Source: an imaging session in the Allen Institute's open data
# Inhibitory cells at the top of visual cortex fill the gaps between pictures

When a picture fails to appear in a regular stream, half the inhibitory neurons in this patch of mouse visual cortex become more active. It looks like surprise. Yet the cells that will do it can largely be picked out from how much they prefer an empty screen, and they carry on long after the mouse has stopped working for rewards. They are commonest near the cortical surface. Near the end of the session, when a film begins, the same superficial population goes quiet for about 80 seconds, more deeply than in any minute of the preceding hour.

## The circuit and the experiment

Cortical inhibition comes from several families of cells. Parvalbumin cells restrain the cell bodies of excitatory neurons, and somatostatin cells restrain their dendrites. VIP cells mainly inhibit somatostatin cells, which inhibit them in return. Layer 1, the outermost tenth of a millimetre or so, has its own inhibitory cells, including neurogliaform cells, among the dendritic tufts that receive feedback from other areas.

In this four-month-old female mouse, all these families carried the calcium indicator jGCaMP8s. The recording follows 601 inhibitory cells in primary visual cortex, at eight depths from 42 to 310 µm, about nine times a second. Nothing in it tells the families apart, so every assignment to a family below is a guess. Activity is given as a percentage of each cell's average brightness during the task.

The mouse ran freely on a disc. After five minutes of grey screen, natural pictures flashed for an hour, a quarter of a second on and half a second off. One of eight pictures repeated until another replaced it, and licking at the change earned water. On 204 occasions a flash was skipped. Five more minutes of grey and ten showings of a 30-second film ended the session. At this stage of the protocol a trained mouse meets a new set of pictures, though the recording cannot confirm that this was her very first sight of them.

She worked for only 13 minutes. In that time she reported 47 of 63 changes and licked at 5% of repeats. Afterwards she reported 5 of 259 changes, but kept running, at an average of 30 cm/s against 35 before. The session therefore separates working from moving unusually well.

## Half the cells climb when a picture is missing

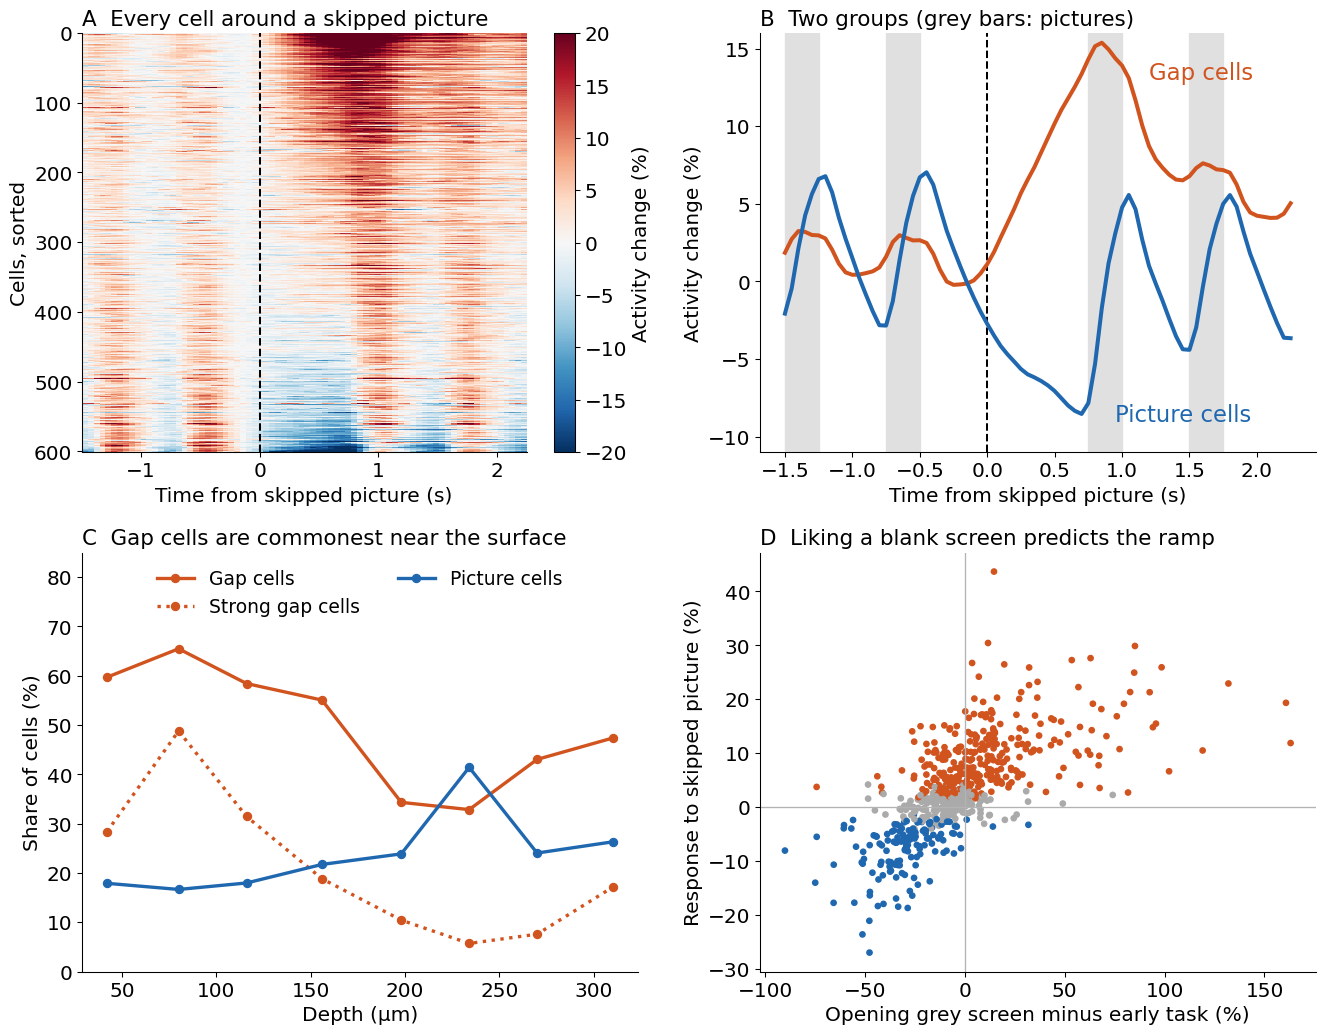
An ordinary flash raised activity within about 50 ms. In its first third of a second, compared with no flash, it excited half the cells (38% on a stricter allowance for glow from surrounding fibres) and held down about a fifth. A skipped flash also divided them. In 301 cells, called gap cells here, activity climbed through the blank, by a median of 9%. In 141 others, called picture cells, it sank by a median of 6%. The groups are the two ends of a continuum (panel A), and a cell's place on it held between the first and second halves of the task (correlation 0.87).

The climb was a nearly straight ramp that peaked about a tenth of a second after the next picture arrived (panel B). It appeared on 96% of skipped flashes. It was larger during steady running (11%) but survived on the few occasions when the mouse stood still (4–7%). It belongs to the cells themselves, because the surrounding fibres behaved alike around both groups.

Gap cells made up 61% of cells at 42–116 µm and 40% at 198–310 µm (panel C). Strong ramps, above 10%, were more sharply layered: 49% of cells had one at 80 µm and only 6% at 234 µm, with a partial return to 17% at the deepest level.

Such ramps are known in VIP cells of layer 2/3 (Garrett et al., 2020, eLife). Here they involve 60% of the cells at 42 µm, where VIP cells are normally a minority. Ramping is therefore probably shared by other layer 1 families. Picture cells, commonest at 234 µm, plausibly include somatostatin and parvalbumin cells driven by local excitation.

## The ramp looks like a return to the blank-screen state

A cell signalling a broken prediction should wait until the picture is overdue. Strong gap cells did not wait. They began rising about 150 ms before the picture was due, roughly 350 ms after the last one vanished. They did so in ordinary cycles too, where the next picture cut the rise short. A skipped flash let it continue. Their small bump at each picture is thus largely the start of the ramp, and only about one gap cell in five was reliably excited by the picture itself.

These cells were also active when there was no rhythm to predict. During the opening grey screen, strong gap cells were a median of 14% more active than in the first five minutes of the task, while picture cells were 29% less active. Across all cells, this preference for grey predicted the response to a skipped flash with a rank correlation of 0.73 (panel D). The relation held at every depth, at matched running speeds, and among gap cells alone (0.45). It held again for the closing grey screen (0.59), where slow drift would have worked in the opposite direction.

The simplest mechanism is release. Each picture recruits inhibition onto gap cells, and as that inhibition wears off they rise toward their blank-screen level. This agrees with the opposite contrast preferences of VIP and somatostatin cells (Millman et al., 2020, eLife), and with evidence that cortical ramps occur in naive mice and reflect relaxation after a stimulus (Huang et al., 2026, Science Advances).

Release may not be the whole account. A third of gap cells did not prefer the opening grey screen. And because the rhythm never varied, a learned sense of timing cannot be excluded.

## The balance shifts within minutes of meeting the pictures

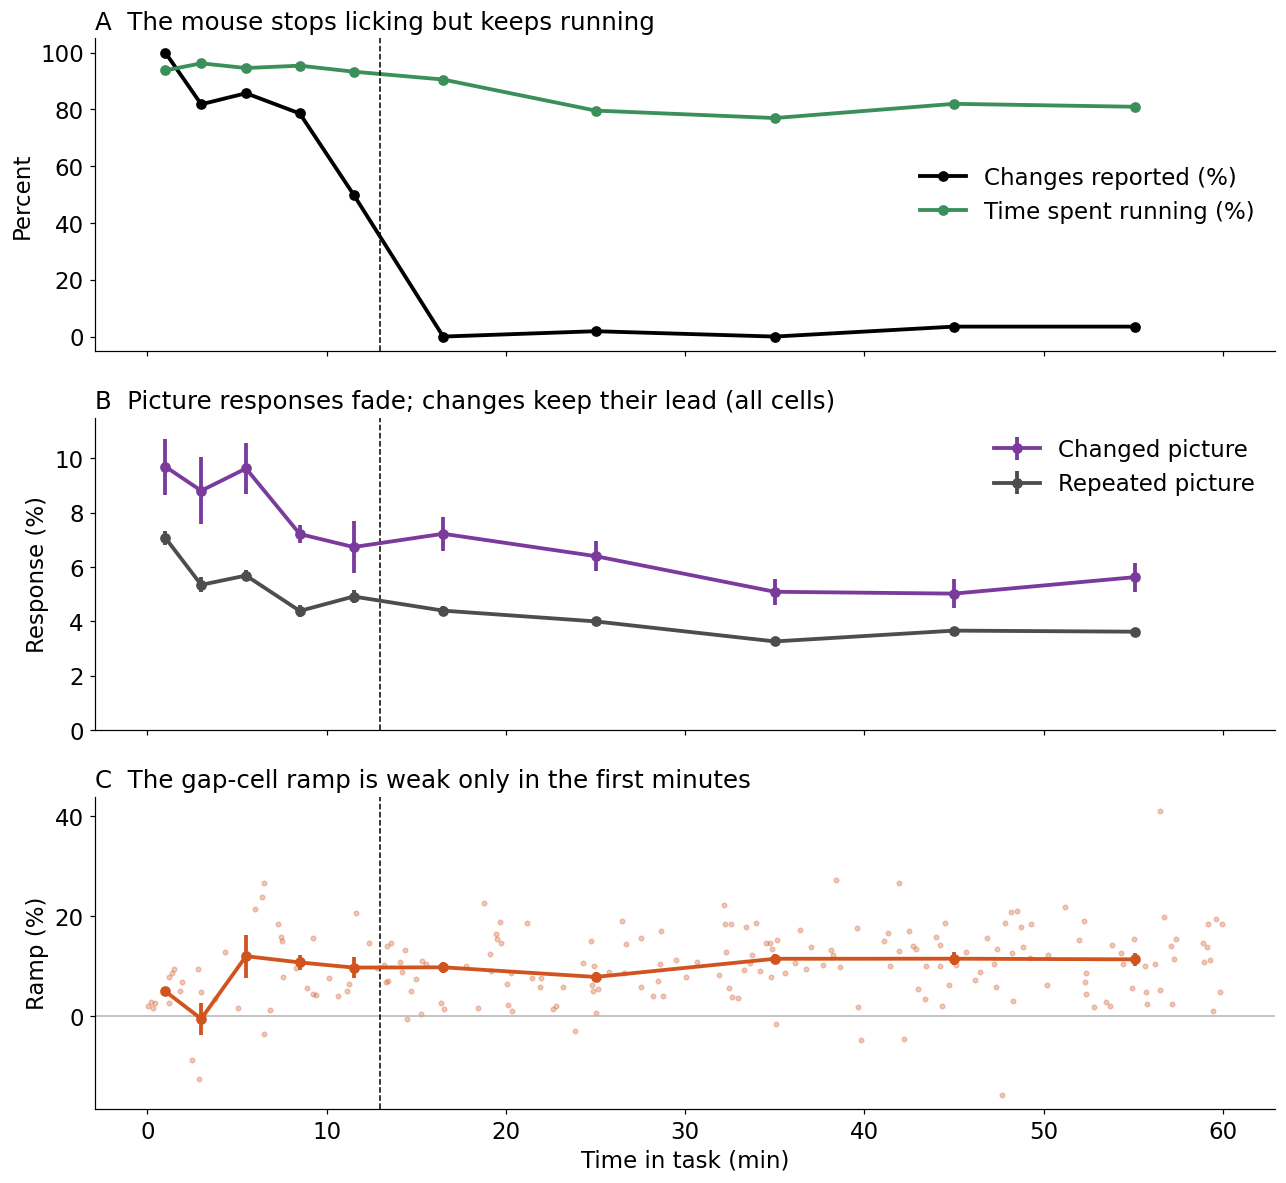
The population's response to a repeated picture halved, from 7.1% in the first two minutes to 3.5% in the second half hour (panel B). Four cells in five declined. Most of the fall came while the mouse was still working, and there was almost no step when she quit: 4.6% in the five minutes before and 4.4% in the five minutes after. The halving remained during steady running without licks. Overall brightness changed by only 3%, so fading of the indicator does not explain it.

The ramp moved the other way (panel C). It averaged 3.0% over the 16 skipped flashes of the first four minutes and 10.6% thereafter. This is the less secure trend, since it rests on few early trials and a dividing line chosen after the fact. Licking explains part of it: the nine early trials free of licks averaged about 5%. The growth with time nevertheless survived allowance for running, licking and which picture was showing.

Garrett and colleagues found that VIP cells are driven by novel pictures and show little activity when those are skipped, whereas with familiar pictures they ramp. A strong ramp in a nominally novel session is thus unexpected. One guess is that part of the passage from novel to familiar takes only minutes, as the excitation evoked by each picture weakens and its suppressive effect comes to dominate. Ordinary adaptation to flashing, settling arousal, or an earlier encounter with these pictures could give a similar result.

## The cells keep marking changes that the mouse ignores

While the mouse worked, a changed picture evoked 1.55 times the response to a repeated one. After she quit, the ratio was 1.51, and 1.47 during steady running. Repeats soon after a drink ride on a rebound in activity, however, and leaving out those that followed licks gives 1.8 while working against 1.6 afterwards. Each figure is uncertain by about 0.2, so engagement may add modestly to a signal that mostly survives without it.

On ignored changes, 217 cells responded reliably more than to repeats and only 13 responded less. The extra response was largest at 42 µm (3.4%) and smallest at 234 µm (0.8%), and it was gone by the next flash. A single flash's population response distinguished an ignored change from a repeat 81% of the time, where guessing gives about 50%.

The ramp also outlasted the work, at 10.9% in minutes 4–13 and 10.6% afterwards, although allowing for movement and prior activity hints at a small decline.

Changes still affected behaviour. After changes that drew no lick, the running mouse slowed by 10 cm/s, against 3 cm/s after repeats. She apparently still saw the changes and had lost the motive to report them. The probable source of the extra response is adaptation specific to each picture: repeats use tired inputs, and a new picture recruits fresh ones. That mechanism needs no interest in water.

## Inhibitory activity falls when the mouse halts to drink

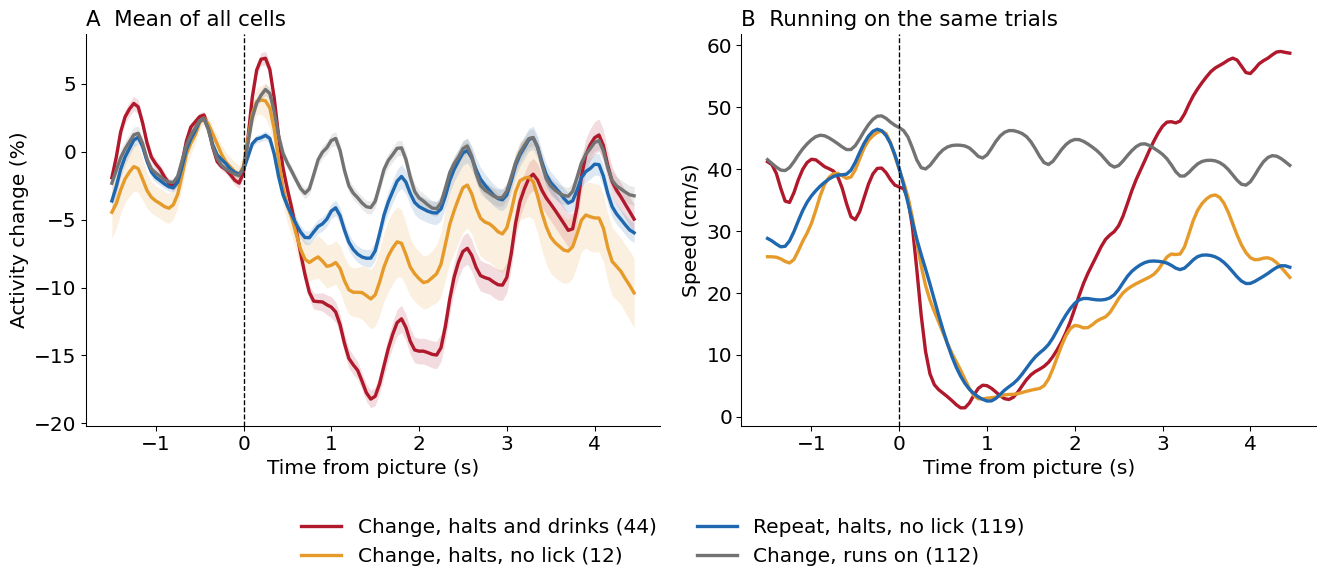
Reward might be expected to excite many of these cells, since it activates most VIP cells across the cortex during early learning of an auditory task (Szadai et al., 2022, eLife). Here the brief response to a rewarded change gave way to a broad fall. Over 57 rewards, five of them free, 540 cells dropped reliably and three rose. The population averaged 13% below its prior level between 0.75 and 2.25 seconds after the change, reached its lowest point near 1.5 seconds, and had largely recovered by four seconds. Gap cells fell twice as far as picture cells, 16% against 8%.

Much of this goes with stopping. Starting to run raised activity in 95% of cells, by 12% on average across the population, with little further gain above about 15–30 cm/s. Halting at a repeated picture lowered activity by 5%, halting at a change without licking by 9%, and halting to drink by 14%. A change through which she kept running lowered it by only 2%. But rewarded halts came early in the session, when activity had further to fall, and all three kinds of halt ended at a similar level, 4–6% below the task average. In the 12 minutes after she quit, when activity was still as high, halts at repeats lowered it by about 10% without any water.

A plausible mechanism is the withdrawal of a shared drive that accompanies running, perhaps from acetylcholine. Whether water itself contributes is open. Rewarded halts were more abrupt than the others, and five late rewards taken at a standstill produced a fall of only 4%. Movement of the brain during licking may add to the effect, though a shift of focus should brighten some cells as it dims others.

## Superficial cells fall quiet for 80 seconds after the film begins

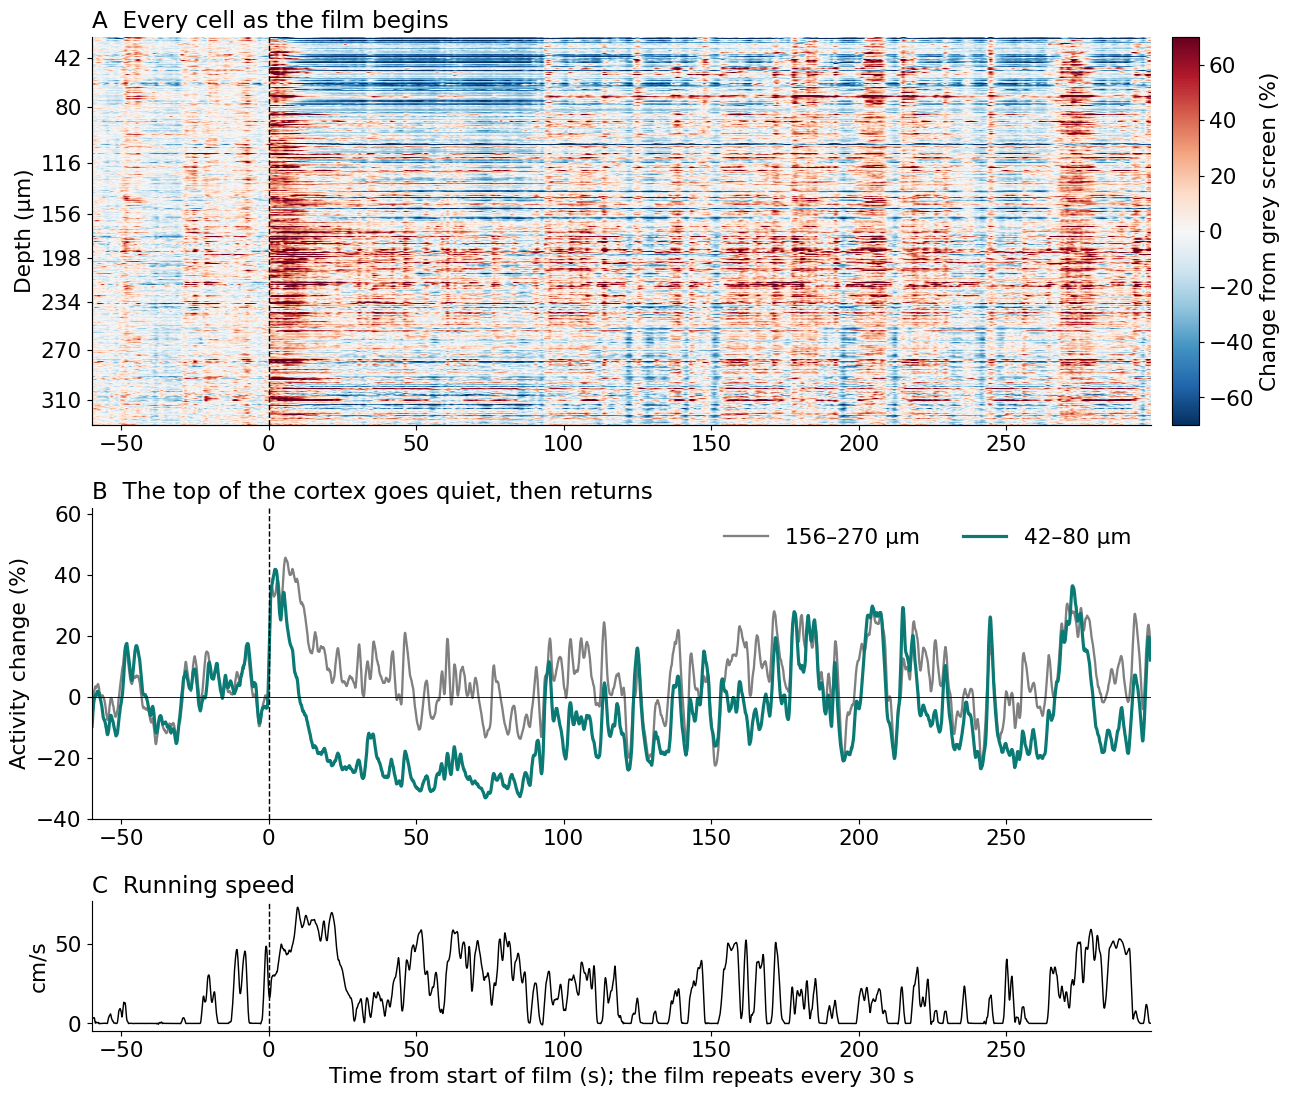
The start of the film produced the strongest sustained burst of the session. Nine cells in ten rose, and the population averaged 34% above its grey-screen level for eight seconds. The mouse broke into a sprint. Then the layers parted. About ten seconds in, the 151 cells at 42–80 µm sank below their grey-screen level, and they stayed low until about 93 seconds, when they came back abruptly.

Between 30 and 90 seconds these cells averaged 26% below their grey-screen level, while cells at 156–270 µm averaged 1% above theirs. The lowest minute that the superficial cells had reached in the previous 69 was only about a third as deep. Their large calcium events fell from 2.7 to 1.0 per cell per minute, while events in the deeper cells rose from 1.9 to 2.8. Gap cells bore most of the loss, falling 37%. Picture cells at the same depths stayed at their grey-screen level, though below the level they reached later in the film.

The film's content cannot be the whole cause, because the same footage played six more times from two minutes onward, and the superficial cells then averaged only 2% below their grey-screen level. Running alone is also an unlikely cause, although the mouse ran through all but a few seconds of the quiet spell. The suppression was absent when she ran later in the film, and when she ran fast for whole minutes during the task.

Widening blood vessels can dim two-photon signals appreciably (Yogesh et al., 2025, eLife). But a shadow cast from the surface should also dim the middle depths, and strongly suppressed cells lay beside little-affected neighbours. A smaller dip of 10% at 310 µm likewise singled out gap cells, which fell 25% while the other cells there rose 4%.

This happened once, so its mechanism is a guess. In auditory cortex, somatostatin cells that send axons to layer 1 tightly control the sensory responses of inhibitory cells there (Abs et al., 2018, Neuron). Continuous, rich stimulation in a startled animal might lock this contest in favour of the somatostatin side until arousal subsides. Against that, picture cells as a group were no more active during the quiet spell than afterwards, so a small subset of them, or a neuromodulator, would have to be responsible.

## Broad, steady activity still identifies each picture

These cells use a dense code. The typical responsive cell scored 0.19 on a sparseness scale where 0 means equal responses to all eight pictures and 1 means a response to only one. Fewer than one in ten scored above 0.5. Activity mostly wandered around a sustained level. Large events that stood well clear of the noise came about once a minute in the median cell, lasted about 1.6 seconds at half height and rose by about 50%. These are presumably bursts, since single spikes cannot be resolved.

Even so, 80% of cells responded differently to different pictures. The pattern of activity across the population identified the picture on 99% of single flashes from held-out stretches of the task, where chance is 12.5%. That includes activity lingering from earlier repeats; the rise evoked by one flash alone gave 78%. Gap cells carried this information too, reaching 87% against 99% for an equal number of picture cells.

Preferences outlasted the fading of responses. A selective cell's profile across the eight pictures correlated at a median of 0.80 between the two half hours, no worse than between interleaved samples (0.78). Its single favourite stayed the same in only 53% of cases, but interleaved samples did no better, which points to near ties more than drift. The first 13 minutes stood slightly apart from the rest, yet the patterns from that period still identified 95% of flashes in the last quarter hour. Inhibitory cells probably inherit this broad, stable tuning by pooling many nearby excitatory neurons, each cell with a slightly different fixed mixture.

## The same partnerships exist with nothing on the screen

During the opening grey screen, the two groups already fluctuated partly separately. Among cells at different depths, pairs of gap cells correlated at 0.11 on average and pairs of picture cells at 0.10, but mixed pairs at only 0.01. Allowing for running narrowed this to 0.08 within groups and 0.04 between them. On the closing grey screen only gap cells stood out, at 0.19, against 0.10 for picture cells and 0.08 for mixed pairs.

Cells that fluctuated together on a blank screen also varied together from flash to flash. With running and the population-wide signal set aside, the pattern of pairings in the task matched that of the opening grey screen at 0.40 and the closing one at 0.49, against zero with cell identities shuffled. Blank-screen pairings said little about which of the eight pictures two cells preferred, matching at only about 0.1.

One guess is that these partnerships reflect what kind of cell a neuron is more than what it sees. That would fit the finding that molecular type predicts both an inhibitory cell's dependence on brain state and its correlations with other cells (Bugeon et al., 2022, Nature).

## What this suggests

In this one mouse, inhibitory activity changed hands as the screen changed. Pictures favoured one set of cells, and blanks favoured a more superficial set. Running raised both, while the decision to stop working altered little. If the superficial set includes VIP and neurogliaform cells, each pause in visual input should change how the dendrites of excitatory neurons are inhibited, and so how they receive feedback. Excitatory neurons and pupil size were not measured here, so that consequence, and the role of arousal, remain untested.

